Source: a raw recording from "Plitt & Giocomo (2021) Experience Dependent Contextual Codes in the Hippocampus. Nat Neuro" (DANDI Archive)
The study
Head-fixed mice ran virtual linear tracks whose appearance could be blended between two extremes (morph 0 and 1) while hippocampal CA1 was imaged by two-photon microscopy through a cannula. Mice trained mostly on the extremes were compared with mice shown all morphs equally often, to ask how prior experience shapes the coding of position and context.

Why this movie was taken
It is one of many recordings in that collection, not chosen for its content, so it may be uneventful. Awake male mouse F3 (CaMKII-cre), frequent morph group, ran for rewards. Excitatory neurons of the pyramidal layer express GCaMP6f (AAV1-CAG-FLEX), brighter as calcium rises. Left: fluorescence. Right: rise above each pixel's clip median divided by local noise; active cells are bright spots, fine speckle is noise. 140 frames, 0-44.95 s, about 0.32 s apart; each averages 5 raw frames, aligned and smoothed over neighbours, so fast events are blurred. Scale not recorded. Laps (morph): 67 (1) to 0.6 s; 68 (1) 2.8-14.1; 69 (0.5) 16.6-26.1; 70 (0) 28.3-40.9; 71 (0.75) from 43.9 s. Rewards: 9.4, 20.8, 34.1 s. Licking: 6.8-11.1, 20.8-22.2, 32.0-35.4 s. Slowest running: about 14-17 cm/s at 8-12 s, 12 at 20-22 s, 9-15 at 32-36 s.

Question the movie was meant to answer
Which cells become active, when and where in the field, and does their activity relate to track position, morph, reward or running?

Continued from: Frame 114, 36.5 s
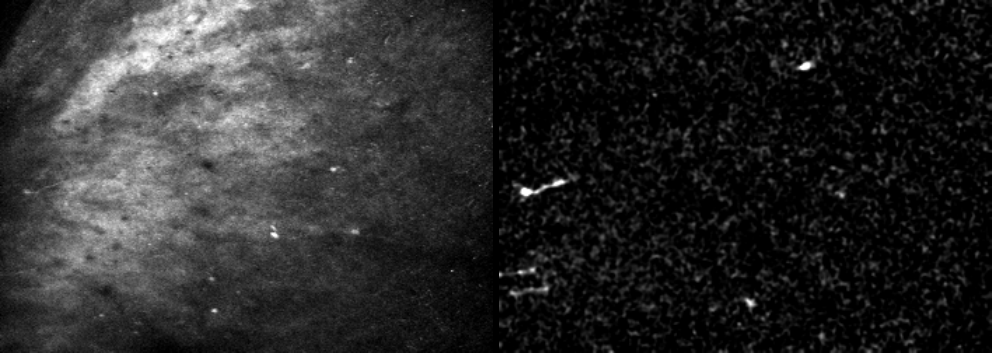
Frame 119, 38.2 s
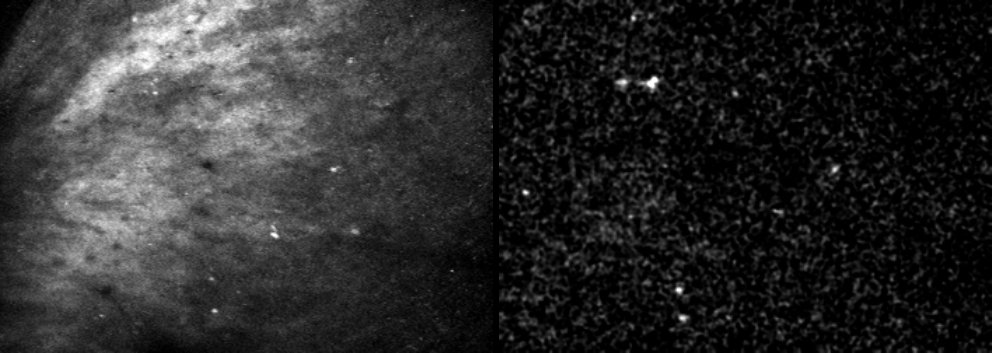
CA1 hands activity from the post-reward ensemble to a new set of cells as the mouse runs on, no longer licking, through the morph 0 track. The neuron at the field's edge loses calcium from its branch first, by 37.2 s, while its compact part fades slowly and is still faintly raised at 38.2 s. This fits a soma or thick dendrite clearing calcium more slowly than a thin branch with more membrane per volume. The two neighbouring processes are lost by 37.5 s, as is the sparse-region cell, whereas the compact site that came on at 36.5 s peaks around 36.9-37.2 s and is nearly gone by 37.8 s.

Two other sites rise at 37.5 s, one already fading by 38.2 s. The dense-band cell with the curved process, active in earlier laps, rises briefly at 37.8 s as a spot. At 38.2 s (about 330 cm) the linked pair in densely labelled tissue switches on. It is the pair that fired near 200 cm at 32.0 s, so these cells probably have two fields on this track, or answer to something besides position. The wider turnover fits successive place fields, though speed could contribute. A further rise coincides with a steadily bright spot, so motion could mimic it. The presumed dendrite's beaded line, seen late in lap 69, is absent here.

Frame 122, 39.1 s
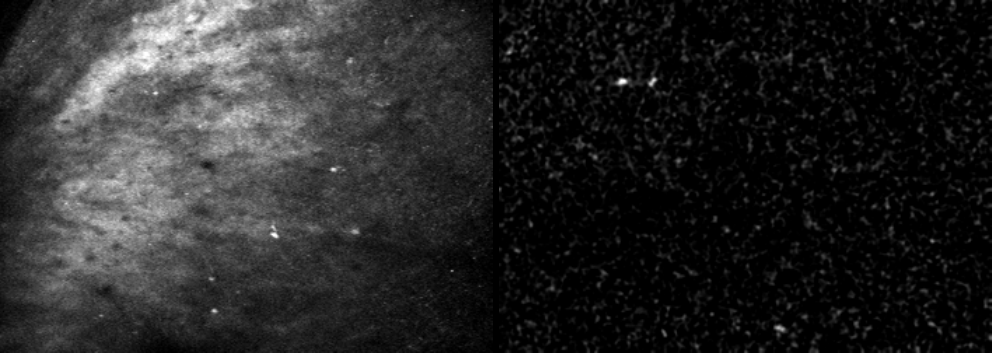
CA1 narrows to one strongly active structure as the mouse runs through the later part of the morph 0 track (about 330-370 cm). The linked pair in the densely labelled tissue strengthens by 38.5 s and holds to 38.8 s. A thin bridge joins its two ends, which supports one neuron whose calcium-filled processes pass through the focal plane. By 39.1 s the bridge is nearly lost and the initially stronger end has shrunk sharply, also in raw fluorescence, while the other end, slower to brighten, stays bright. The same end led and the same end lagged at 31.7-33.0 s, so the offset belongs to the structure: calcium may rise and clear more slowly at the lagging end, or two neurons may have overlapping activity. Spiking has probably slowed or stopped.

The edge end of the presumed dendrite is weakly raised at 38.5-38.8 s without its inner segments, again suggesting a separate cell. The other sites active at 38.2 s fade in turn and are gone by 39.1 s. A new sparse-region site appears faintly at 38.5 s, is clear by 38.8 s and is already weakening at 39.1 s. With no licking, this brief turnover again fits successive place fields, though one lap cannot exclude running or chance firing.

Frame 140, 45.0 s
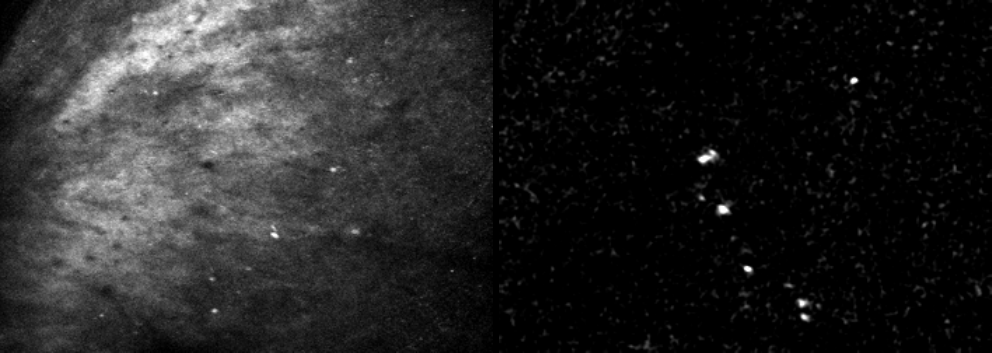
CA1 passes activity through one more set of cells as lap 70 (morph 0) ends, quietens between laps, then recruits at the start of lap 71 (morph 0.75) cells seen early in laps 68 and 69. The linked pair is gone by 40.1 s, when about six sites are active; one is the central cell that fired around reward in lap 69, now near 410 cm. By 41.1 s, just after lap end, most have given way to different sites.

An elongated structure at 41.1 s shrinks to a compact body at 42.0 s and is lost by 43.0 s. A thin process leads into the body, which touches the steadily bright central spot, and nothing dims beside it, so this is probably real firing. The same body fired in the previous gap (27.5-28.5 s), so this neuron may mark the time between laps.

One site appears at 43.0 s, before lap onset (43.9 s), and is gone by 45.0 s. Among those lit at 44.0-45.0 s, one fired at the start of laps 68 and 69, one early in lap 68 and one around the onset of lap 69. All three were silent early in lap 70. Early in the lap, morph 0.75 thus resembles morph 1 and 0.5 more than 0, as context coding predicts, though single laps cannot exclude chance. The clip ends before the presumed dendrite's usual position.

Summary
CA1 pyramidal neurons combine CA3 and entorhinal input under strong inhibition, so few fire at once. Spikes admit calcium, which GCaMP6f reports with a delay. Small groups of cells replaced one another, each typically raised for about a second, as the mouse ran. Activity was lower between laps, but certain cells fired there: one just after laps 67 and 68 (1.0, 14.6 s), another after laps 69 and 70 (27.8, 41.4 s).

Much of lap 68's order (morph 1) repeated on lap 69 (morph 0.5), including a beaded line, probably dendritic, at 5.8-7.4 and 19.4-21.0 s. The line lit again at 24.6 s. Lap 70 (morph 0) recruited mostly different cells, with a linked pair at 32.0 s that fired again at 38.5 s. Around each reward (9.4, 20.8, 34.1 s) activity narrowed and faded within about a second, then resumed at 11.3, 22.3 and 35.6-36.5 s as slowing and licking ended. Early lap 71 (morph 0.75) recruited some early cells of laps 68 and 69 (44.0-45.0 s).

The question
Partly. Position is the best-supported driver. Cells returned on laps 68 and 69 at matching places: about 40 and 50 cm, 60 and 90 cm, 120 and 130 cm, and 190 and 180 cm for the line's onset. The two laps' site-by-position maps correlate at 0.35, above the 0.21 expected by chance at the 95% level. Lap 70 matches neither, and lap 71's start resembles laps 68 and 69 but not 70. This fits a context-dependent map, but there is one complete lap per morph, and CA1 fields need not appear on every lap [PMC10120768]. A pair of same-morph laps in another mouse of this collection also matched only weakly. Some cells fired near 200-230 cm at morph 1 and 0 alike (6.8, 32.3 s).

Reward-time turnover on laps 69 and 70 happened while recorded position barely changed (about 260 and 253 cm), so position is not the whole story. Licking or slowing alone did not sustain firing (10.3, 22.0, 35.2 s). Onsets near delivery (9.1, 21.0, 34.3 s) cannot separate reward from anticipation, and speed remains confounded with both.

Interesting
1. The beaded line's edge end lit 0.3-0.8 s after the inner end and also ended later in all three events (7.1, 20.0, 24.6 s), and was weakly raised largely alone at 30.7 and 38.8 s. The delay is far too long for spike conduction. A slower compartment or a second neuron with a later field could explain it. The timing is fairly secure, the identity is not. Volumetric imaging of sparsely labelled cells would test it.

2. Firing returned about 1.5-2 s after every reward, largely in different cells, and on lap 70 it began before the recorded position moved on. CA1 may mark the end of consumption or restart of running. In other work, some CA1 cells follow reward rather than place, in sequences spanning the lap [PMC12229899]. Moving or omitting rewards would test this here.

3. Some cells seem tied to lap boundaries (1.0 and 14.6 s; 27.8 and 41.4 s), and one weakly raised at 0.0 s, near the end of lap 67, is strong at 45.0 s, early in lap 71. They could code track ends or the change of scene. Confidence is low, with two events each. Varying the gap's length over many laps would separate these.

